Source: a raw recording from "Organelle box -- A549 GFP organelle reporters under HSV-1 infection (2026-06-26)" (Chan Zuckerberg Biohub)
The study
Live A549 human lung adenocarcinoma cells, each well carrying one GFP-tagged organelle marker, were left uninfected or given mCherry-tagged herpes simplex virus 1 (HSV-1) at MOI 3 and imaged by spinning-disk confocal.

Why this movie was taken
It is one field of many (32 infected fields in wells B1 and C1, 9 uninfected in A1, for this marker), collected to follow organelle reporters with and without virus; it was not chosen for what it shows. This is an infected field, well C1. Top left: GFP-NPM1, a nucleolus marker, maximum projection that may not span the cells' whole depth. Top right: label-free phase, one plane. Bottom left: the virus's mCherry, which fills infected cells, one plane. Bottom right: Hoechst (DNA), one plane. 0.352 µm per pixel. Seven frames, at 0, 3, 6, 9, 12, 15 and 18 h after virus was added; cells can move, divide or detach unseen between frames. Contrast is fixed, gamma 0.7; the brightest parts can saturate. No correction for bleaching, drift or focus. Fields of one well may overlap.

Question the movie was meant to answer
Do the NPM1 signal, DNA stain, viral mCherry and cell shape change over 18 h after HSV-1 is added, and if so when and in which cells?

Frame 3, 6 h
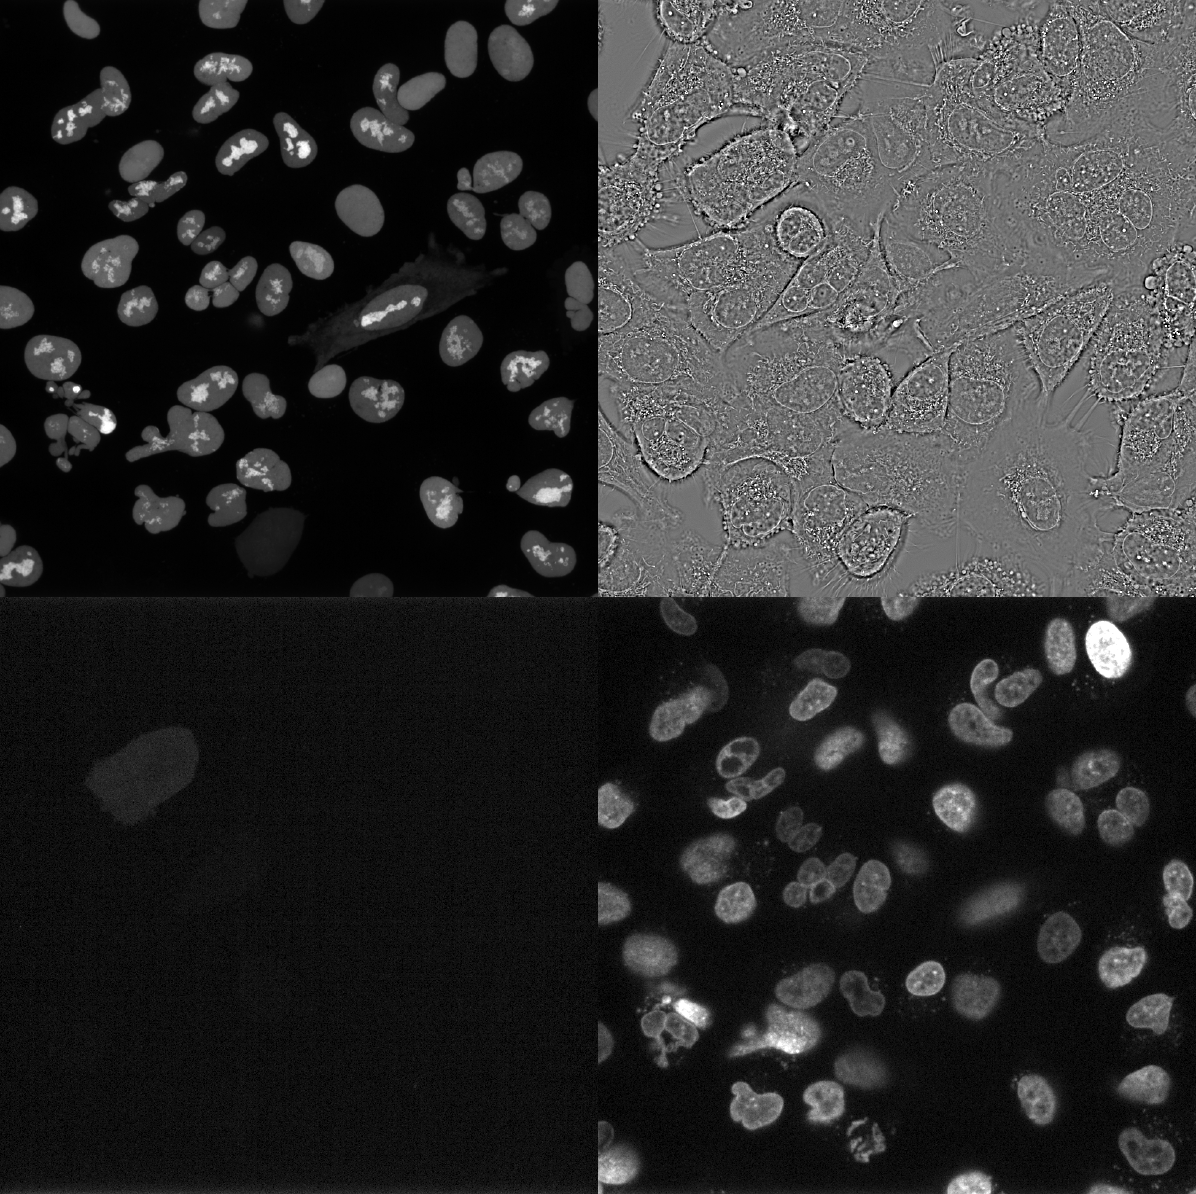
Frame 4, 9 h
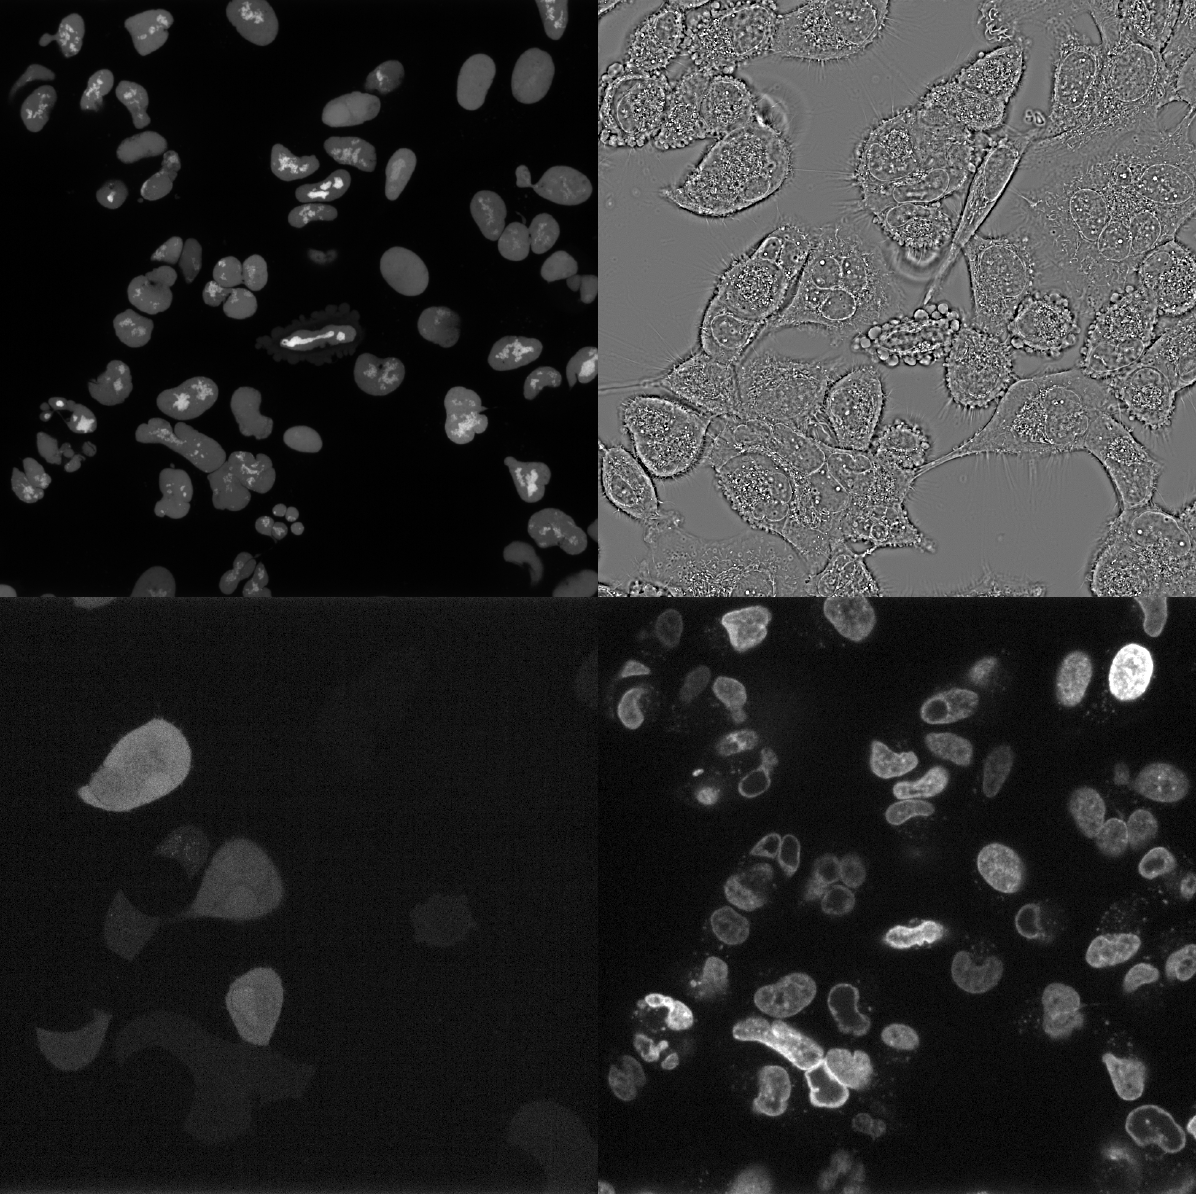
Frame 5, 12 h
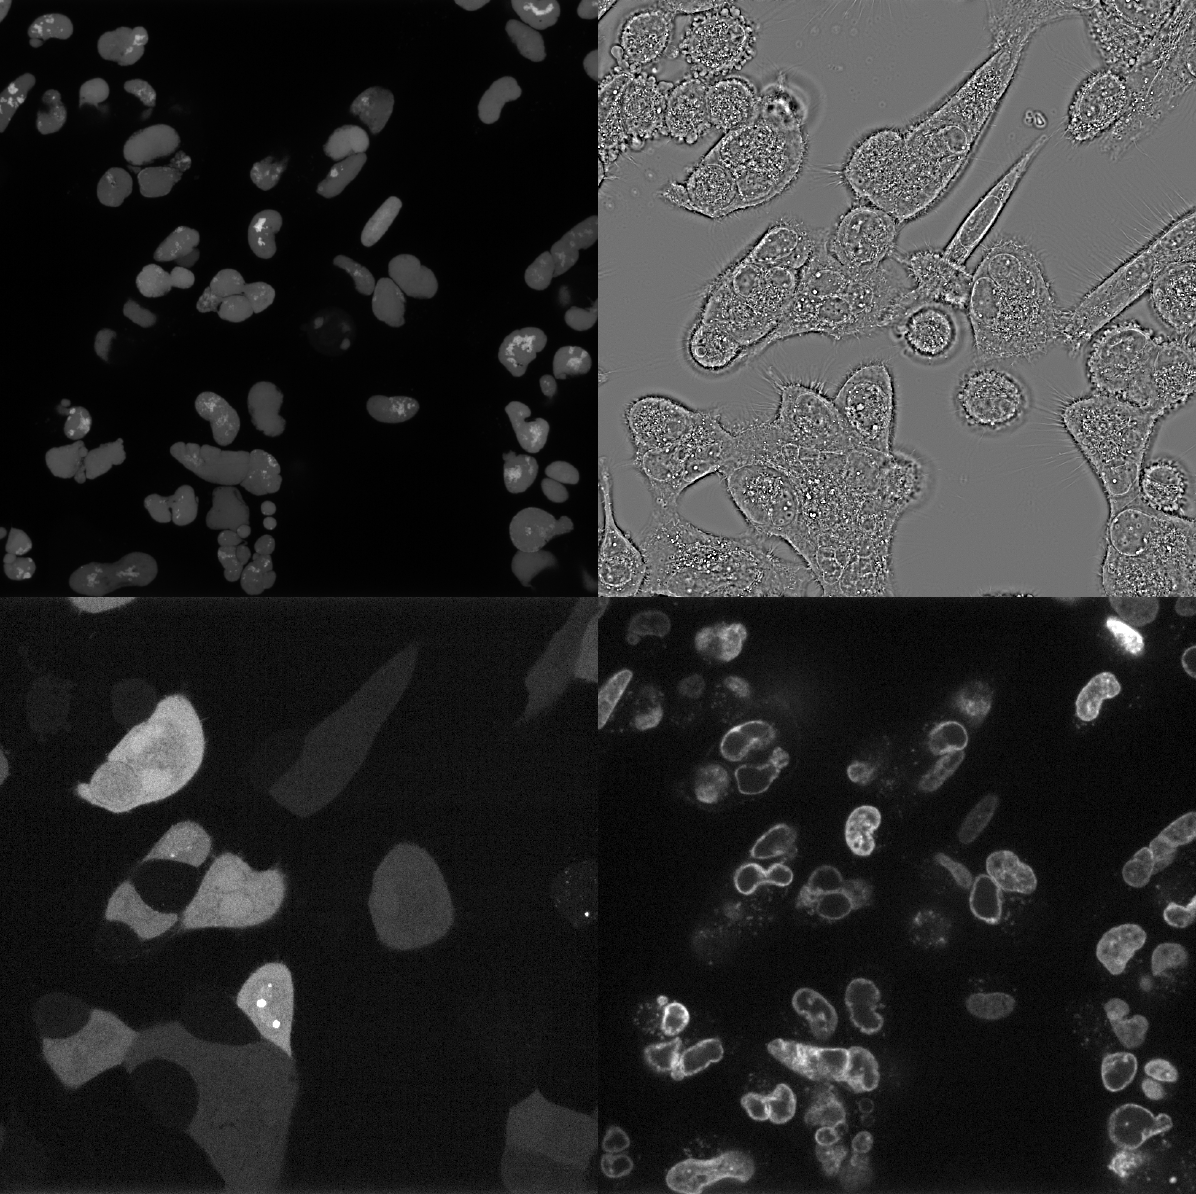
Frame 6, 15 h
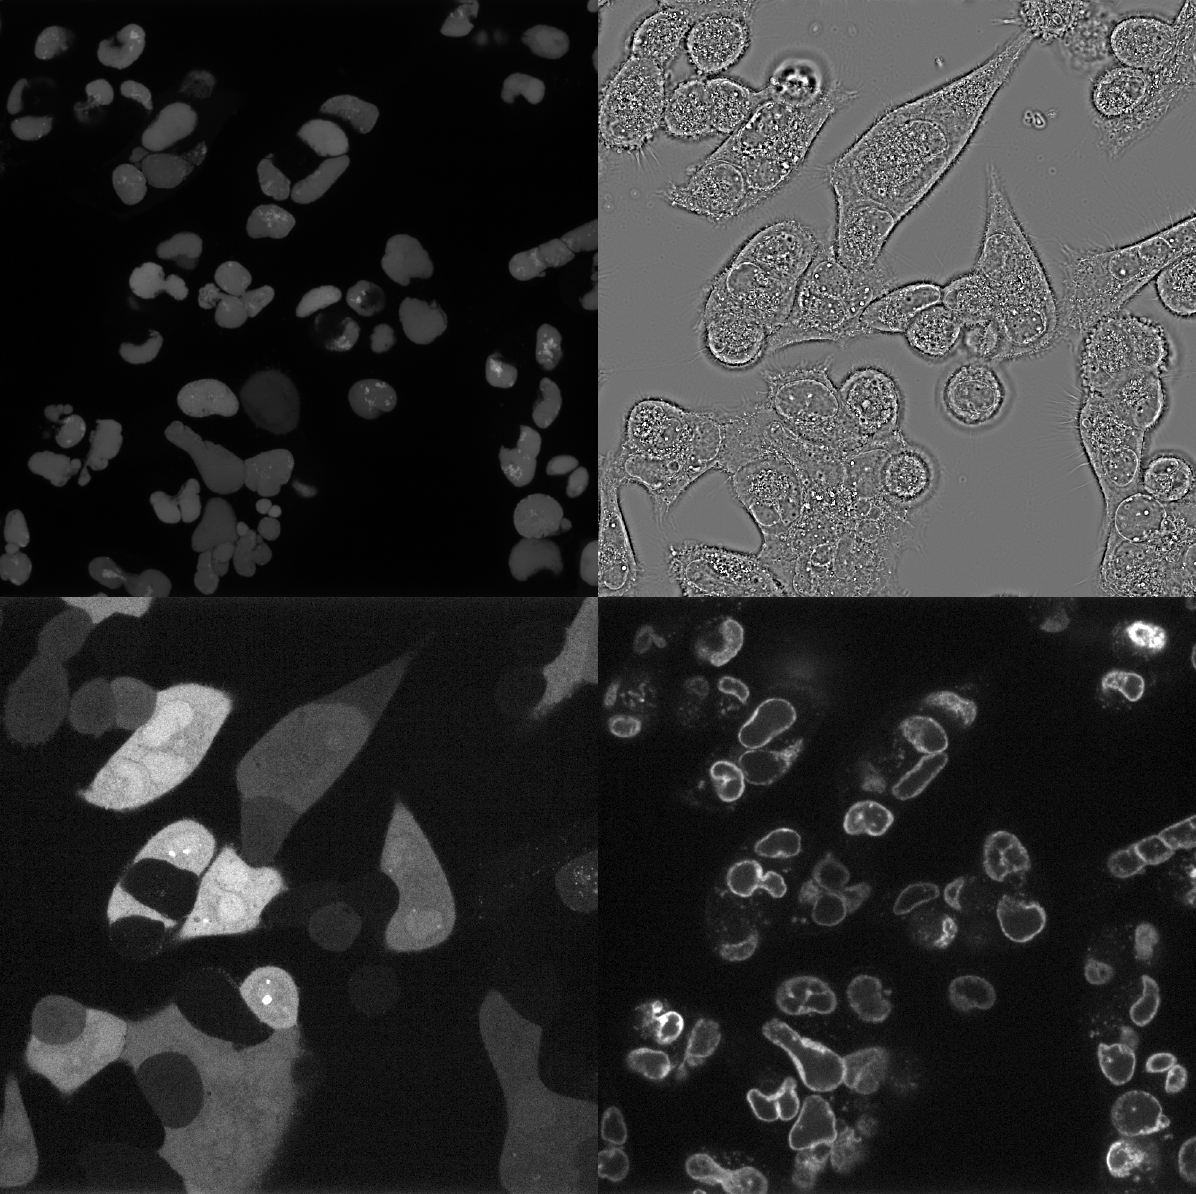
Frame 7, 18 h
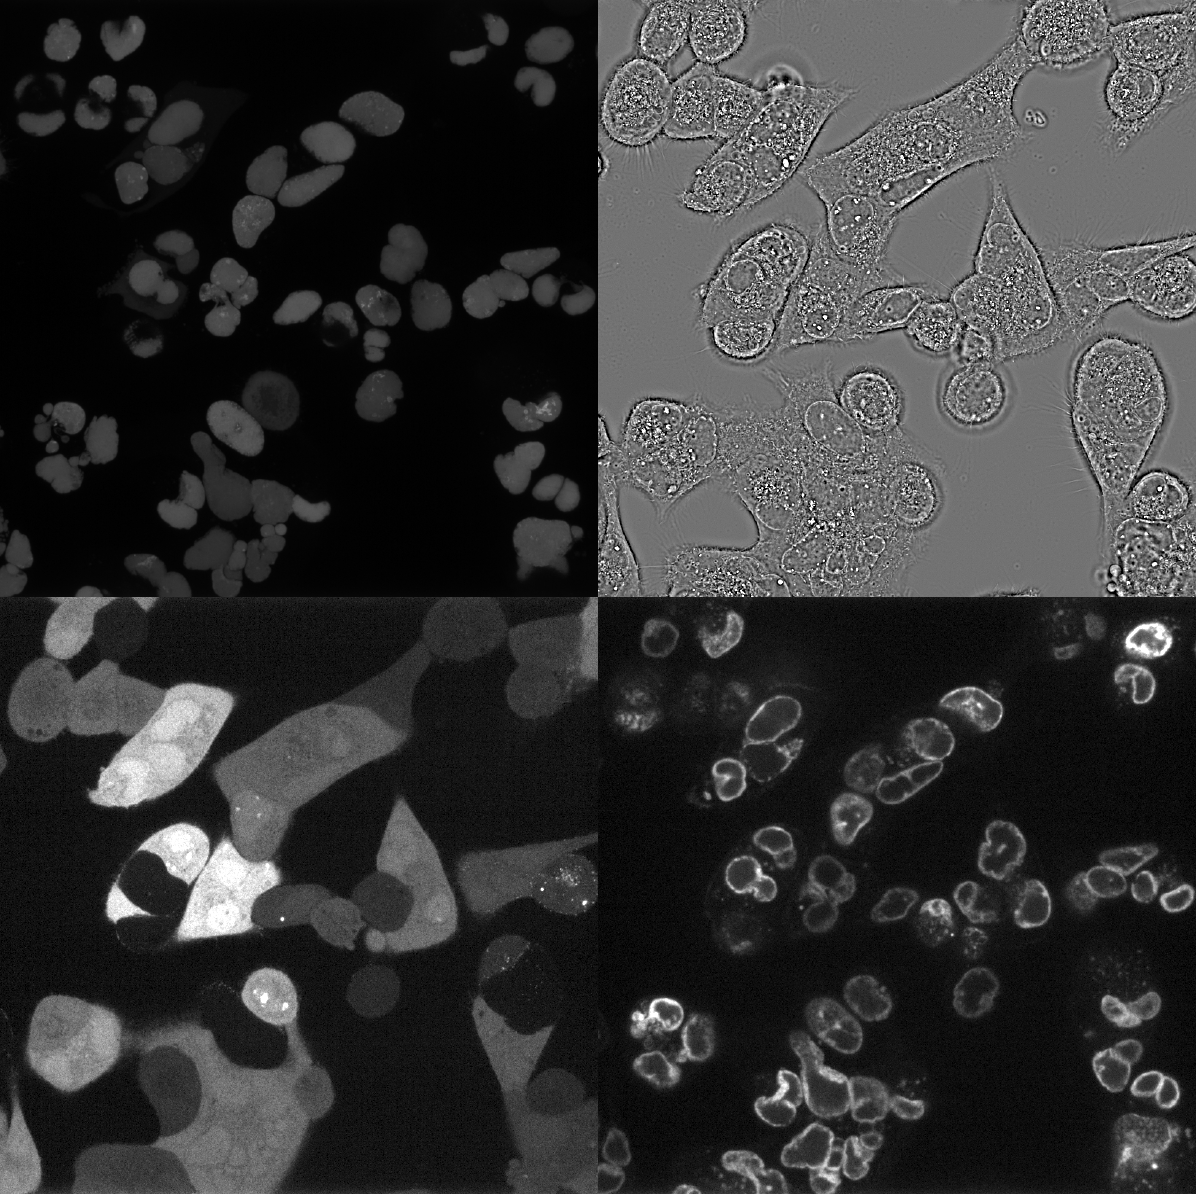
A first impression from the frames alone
A reporter-dark cell goes through the nuclear changes of infection and then releases NPM1 into its cytoplasm. Seen: by 12 h this cell has a hollow nucleus with a thin DNA rim and nearly even NPM1. It stays dark to 18 h, while adjacent cells become the brightest in the field, and at 18 h GFP-NPM1 fills its cytoplasm. Its darkness rules out mCherry bleed-through. Established: chromatin margination accompanies HSV-1 replication compartments. Inference: it may carry replicating virus that lost, silenced or never expressed mCherry, or be blocked after DNA replication but before reporter expression. Uninfected damage by neighbours is also possible. Six hours of darkness beside a hollow nucleus makes simple reporter delay less likely. If common, mCherry-based scoring would miss advanced infections.

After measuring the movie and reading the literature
A virus-altered nucleus in a nearly reporter-dark cell
One cell shows the hollowed-out nucleus typical of herpes infection while showing almost none of the virus's red marker for at least six hours, most likely because it is an extreme low or late marker producer, although a virus with a missing or silent marker was not ruled out.

HSV-1 pushes host chromatin to the nuclear edge as its replication compartment grows, and redistributes nucleolar B23/NPM1. Staining for viral proteins or DNA, z-stacks and later frames would be needed to say why one cell shows such changes without the virus's mCherry. None is available, so what follows establishes appearance, not cause.

The cell is real. Between 9 and 12 h its nucleus hollows (Hoechst rim/core 1.0 to 3.6) and NPM1 becomes even. It sits among the field's brightest cells in a sharply bounded dark area containing its DNA rim. At 18 h NPM1 fills its cytoplasm (3.6 to 30) while nuclear NPM1 falls (215 to 151). GFP is a maximum projection, so it alone could mix overlapping cells, but mCherry and Hoechst are single planes. Saturation and GFP bleed do not explain the picture.

It is not wholly dark. mCherry climbs to about 12, 21 and 30 units above background at 12, 15 and 18 h, 3-4% of its neighbours. This exceeds sideways haze in cell-free areas, yet carries no reliable nuclear imprint. Weak expression and glow from above or below remain indistinguishable.

It is unusual. Of 36 tracked nuclei hollow for three or more frames in four infected movies, only this one stayed below 35 units throughout; a second candidate reached 152 units at 18 h. Four of four other dark, hollow cells followed from 12 h brightened within 3 h. I cannot call this an ordinary lag: hollowing came first in 17 tracks and mCherry in 6 at one threshold, but 7 against 9 at a stricter one, with most in the same frame.

Yet it is not isolated in level. At 18 h, 9 of 113 hollow nuclei were below 35 units, and two in other movies have weak, visible mCherry near 30. In two uninfected movies only 3 of 436 nuclei-frames were hollow, supporting infection, though those wells cannot test harm by infected neighbours.

I favour an infected cell at the low/late tail of reporter expression (about 68%). Cassette loss or silencing, or a block before reporter expression, is possible (about 20%). Cytoplasmic NPM1 is not independent proof of infection, since dim cytoplasmic GFP occurs without virus.

The nearest paper I opened reports 25% of HSV-1-inoculated HeLa cells positive for one viral reporter and negative for a late one; another reports mCherry onsets over 3 h apart. What remains is one live example joining nuclear shape, NPM1 release and near-absent reporter, a new case of a known kind.

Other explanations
1. Virus that lost, mutated or silenced the mCherry cassette, or infection blocked before reporter expression (about 20%). For: advanced nucleus with at most 3-4% of neighbours' mCherry for at least 6 h; 1 of 36 tracks; no nuclear imprint in the residual. Against: a single cell; promoter unknown; signal rises steadily if not haze; other low cells do express. Untested.

2. Uninfected cell altered by infected neighbours (about 6%). For: enclosed by lit cells; dim cytoplasmic GFP also occurs in uninfected fields. Against: hollow nuclei nearly absent there (3 of 436), but those wells lack infected neighbours, so the control is incomplete.

3. Overlap: the nucleus belongs to a lit cell above or below (about 5%). Against: Hoechst and mCherry are single planes by the record, lit cells' nuclei are also bright (nucleus/cytoplasm 1.16-1.26), and phase shows the nucleus in the dark cell. Not excluded without z-stacks; exact plane match is not stated.

4. Optical or display artefact (about 1%). Gamma, saturation and GFP bleed checked. Bleaching would not spare neighbours.

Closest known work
Nearest: PMC12153267 (passages opened): HSV-1 with TagRFP-ICP47 and Venus-Us11, HeLa, MOI 5, 24 h; 25% of cells positive for the first and negative for the late reporter. Same: infected cells missed by one viral reporter. Differs: identified reporters, no nuclear-shape readout in passages read. Left as new: one live cell pairing a hollow nucleus and NPM1 release with near-absent mCherry, cause unknown.

PMC5671993 (passages opened): HSV-1 CMV-promoter mCherry-NLS, Vero, MOI 5; onset differs by more than 3 h. Same: variable live mCherry onset. Differs: 12 h, no hollow-dark cells in what was read.

PMC10374626 (passages opened): low-expression HSV-1 cells called abortive, intermediate ones secondary. Differs: this nuclear phenotype not seen in what was read.

PMC4234296 (passages opened): silenced GFP makes a KSHV reporter unreliable. Same idea; differs in virus, latency and months of culture.

PMC6832731 (passages opened): chromatin margination concurrent with the single enlarged replication compartment. Same nuclear change; no dark cells.

PMC10535440 (passages opened): cites UL24-induced B23 and nucleolin redistribution. PMC3019417 (abstract opening only): B23 redistribution. Same NPM1 change; no dark cells.

PMC10901367 (passages opened): dual-reporter HSV-1; heterogeneous kinetics in single cells.

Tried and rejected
Own mCherry shown by a nuclear imprint: a depth-binned comparison suggested a brighter nucleus at 15 and 18 h, but the local edge test with shifted masks did not support it and was negative at 12 h. Power is poor: a nucleus/cytoplasm ratio of 1.2 predicts about 5 units against a control spread of 3.

Sideways haze as whole cause: not established; vertical haze untestable.

'Nuclear change precedes mCherry' as a general rule: population counts suggested it (27 of 30 hollow nuclei at 6 h and 24 of 57 at 9 h below 20 units), but tracked order did not hold at the stricter threshold (7 hollow first, 9 mCherry first). Dropped.

Second 6-h dark candidate in the main movie (558,265): its first link probably joins different nuclei; the later multinucleate cell was hollow and near-dark at 12-15 h, then 152 units at 18 h. Counted as delay.

field_C_1_6 (405,260): ratio 2.0 and 9 units at 18 h, but not traceable in earlier frames. Not counted.

Cytoplasmic NPM1 as infection-specific: rejected; large dim GFP patches also occur in uninfected movies, including mitotic, dying and whole-cell-dim cells.

